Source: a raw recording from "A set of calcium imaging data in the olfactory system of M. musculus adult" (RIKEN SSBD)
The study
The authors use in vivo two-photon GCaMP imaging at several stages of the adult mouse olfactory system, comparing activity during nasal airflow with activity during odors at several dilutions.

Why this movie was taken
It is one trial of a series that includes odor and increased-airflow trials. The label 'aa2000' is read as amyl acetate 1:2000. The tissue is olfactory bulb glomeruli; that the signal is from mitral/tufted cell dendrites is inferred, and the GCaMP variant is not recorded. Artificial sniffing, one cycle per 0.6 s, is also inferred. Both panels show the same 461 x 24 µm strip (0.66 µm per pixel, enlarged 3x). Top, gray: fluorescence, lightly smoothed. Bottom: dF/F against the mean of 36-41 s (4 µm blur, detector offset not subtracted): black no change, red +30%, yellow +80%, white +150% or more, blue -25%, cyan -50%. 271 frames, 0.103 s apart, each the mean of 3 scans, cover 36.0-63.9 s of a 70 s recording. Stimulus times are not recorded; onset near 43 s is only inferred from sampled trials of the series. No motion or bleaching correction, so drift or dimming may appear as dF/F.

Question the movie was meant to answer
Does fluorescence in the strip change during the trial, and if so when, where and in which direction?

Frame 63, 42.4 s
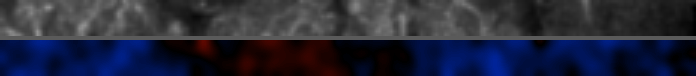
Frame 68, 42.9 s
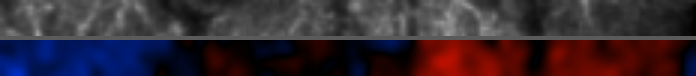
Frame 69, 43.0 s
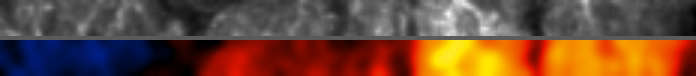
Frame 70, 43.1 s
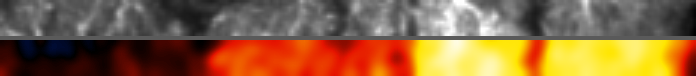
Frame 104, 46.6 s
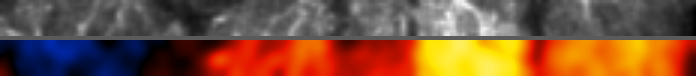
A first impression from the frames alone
Post-odor undershoot seems to follow pre-odor airflow drive rather than odor response size. The regions that cycled with sniffing before the odor (arched patch, inner side of the patch beyond the gap, end patch) are those that sink most afterward, by about 20-24%, 11-18% and 6-10%. The more active middle glomerulus peaked near 90% but had almost no sniff rhythm and returns to baseline; the end patch was barely excited yet still sinks. A simple reading is that the undershoot is loss of airflow-driven calcium contained in the reference, so a glomerulus with none has nothing to lose. The pattern is seen; the cause is inference. It rests on few regions, and the end patch keeps its swing while its mean falls, so at least two processes may be involved.

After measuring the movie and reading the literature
Glomeruli lose sniff rhythm after a strong odor
In one odor trial on a strip of mouse olfactory bulb, the two patches that both pulsed with each artificial sniff and were strongly excited by the odor fell clearly below their starting brightness afterwards and lost much of their sniff rhythm, while an excited patch with no sniff rhythm simply returned to its starting level.

What is missing comes first: there is no repeat odor trial, no nasal-flow record and no trial without sniffing, so the cause is untested. Everything rests on five patches in one odor trial and one airflow trial.

Mitral/tufted dendrites in a glomerulus can be driven by odor and, in many glomeruli, by airflow. The finding asks whether the sag after an odor reflects airflow drive present beforehand.

The sag is real. The arched patch settles at -0.21, right at -0.13, end at -0.07, inner at -0.04; the middle glomerulus, which peaked at 0.92 and had almost no sniff rhythm, returns to baseline. So 4 of 4 sniff-driven patches sag and the one without rhythm does not. The gray panel agrees.

The increased-airflow trial supports part of the interpretation. Without odor, 3 of 4 sniff-driven patches sag by about 0.08 and the middle one does not; the inner patch is the exception.

'Rather than odor response size' fails. The end patch swings most and sags a third as far as the arched patch, equally in both trials. Swing alone gives r 0.53 across patches (p 0.17), odor peak 0.68 (p 0.10), their product 0.98 (p 0.008), but the product was chosen afterwards. The excess of the odor-trial sag over the airflow-trial sag is unrelated to swing (r -0.04) and nearly as well described by odor peak alone (0.78) as by the product (0.82).

In the two patches with both sniff swing and large odor peaks, sniff swing falls to 13% (arched) and 41% (right) after odor. Placebo halves of the pre-stimulus period vary between 63% and 135% in the sniff-driven windows, so these two losses stand out, whereas those after airflow (65%, 75%) do not. The end patch keeps 87%, so pulses of air continued. Right-patch swing begins to return within the window.

My reading, inferred: a common post-stimulus sag in airflow-driven glomeruli, plus an odor-trial suppression where airflow drive meets strong odor excitation. Sensory adaptation, afterhyperpolarisation and local inhibition cannot be separated, and GCaMP nonlinearity could make swing shrink with the mean.

Data handling: averaging three scans still samples 1.66 Hz about six times per cycle and treats all periods alike, so it would not create a selective loss. Detector offset was not subtracted, and the colour dF/F is smaller than the gray dF/F, so sizes are uncertain; the order is not. The reference is the period with sniff drive, so a negative value is relative to an already active state. The excerpt ends at 63.9 s, so full recovery is unseen. One strip plane cannot exclude small axial movement.

The nearest opened paper, PMC13066794, already reports suppression of odor-excited glomeruli after offset. Its link to airflow drive and sniff rhythm is what remains; the probable source paper could not be read.

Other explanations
A. Pre-odor sniff drive alone sets the sag (first reader). For: 4 of 4 against 0 of 1 in the odor trial; airflow trial r 0.80, p 0.04 at n=5. Against: odor trial r 0.53; end patch has the largest swing and a third of the arched sag; inner patch in the airflow trial. 15%.
B. Odor response alone. For: excess sag r 0.78. Against: middle glomerulus, peak 0.92 and no sag; sag without odor. 5% for the whole sag.
C. Nasal flow falls below its earlier value at stimulus end. For: common sag in both trials; flow not recorded. Against as sole cause: end patch keeps its rhythm. 40% as a contributor to (1), under 10% for (2).
D. Indicator nonlinearity: at lower calcium GCaMP also reports a smaller swing, so loss of mean and of rhythm may be one readout effect and not two independent signs. Dividing swing by the current level does not remove the loss (arched 0.060 to 0.006-0.013), but that does not model cooperativity. Would explain part of the swing loss, not the sag. 30% as a contributor.
E. A glomerulus with little resting calcium cannot dip visibly, whether or not airflow supplied that calcium. Fits the middle patch (1 of 1). 25%.
F. Inhibition from odor-driven neighbours. Not separable; 25% as the mechanism of (2).
G. Focus drift or bleaching. Lateral shift at most 0.12 um and a flat middle patch argue against; a small axial shift is not excluded, and arched-window image correlation stays at 0.88-0.90 after the odor, which the activity change could itself cause. 8%.

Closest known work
Nearest: PMC13066794 (opened, passages). Same: two-photon GCaMP6f from mouse mitral/tufted glomerular dendrites; glomeruli excited by odor are suppressed after offset. Differs: passages read do not relate that suppression to sniff swing or to an airflow-only trial ('airflow' and 'spontaneous' gave no match). Left as new: the dependence on airflow drive and the loss of sniff rhythm, seen here in two patches.
- PMC13116878 (opened, passages). Same: basal calcium differs between glomeruli and is partly airflow-driven. Differs: no post-odor analysis in passages read.
- PMC6597857 (opened, passages). Same: artificial inhalation with GCaMP; visible suppression depends on baseline activity, which already predicts that a quiet glomerulus shows no dip. Differs: 0.25 Hz, inhalation-linked suppression.
- PMC4585128 (opened, passages). Same: after 30 s odor, later glomerular responses are reduced for minutes. Differs: tests odor responses, not airflow rhythm.
- PMC7335155, PMC8127944 (opened, passages): nothing on this relation found.

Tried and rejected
- Sniff swing alone as predictor: not enough in the odor trial; no relation to excess sag (r -0.04).
- Odor peak alone: contradicted by the middle glomerulus.
- One proportional rule (sag = M x fractional swing loss): arched 0.25 in both trials, but end 0.61 and 0.33, right 0.23 and 0.33, inner 0.18 and 0.06; and the airflow ratios are not beyond placebo. Rejected as a rule.
- Phase jitter as cause of the swing loss: a phase-free estimate gives the same ratios.
- Lateral motion, repeated frames, saturation: not the cause.
- Colour decoding as the cause: the gray channel agrees.
- First motion script failed and was rerun. Two searches gave little of use; a last search was refused.
- Shift/flip null on position bins: kept only as description, since bins share five patches.

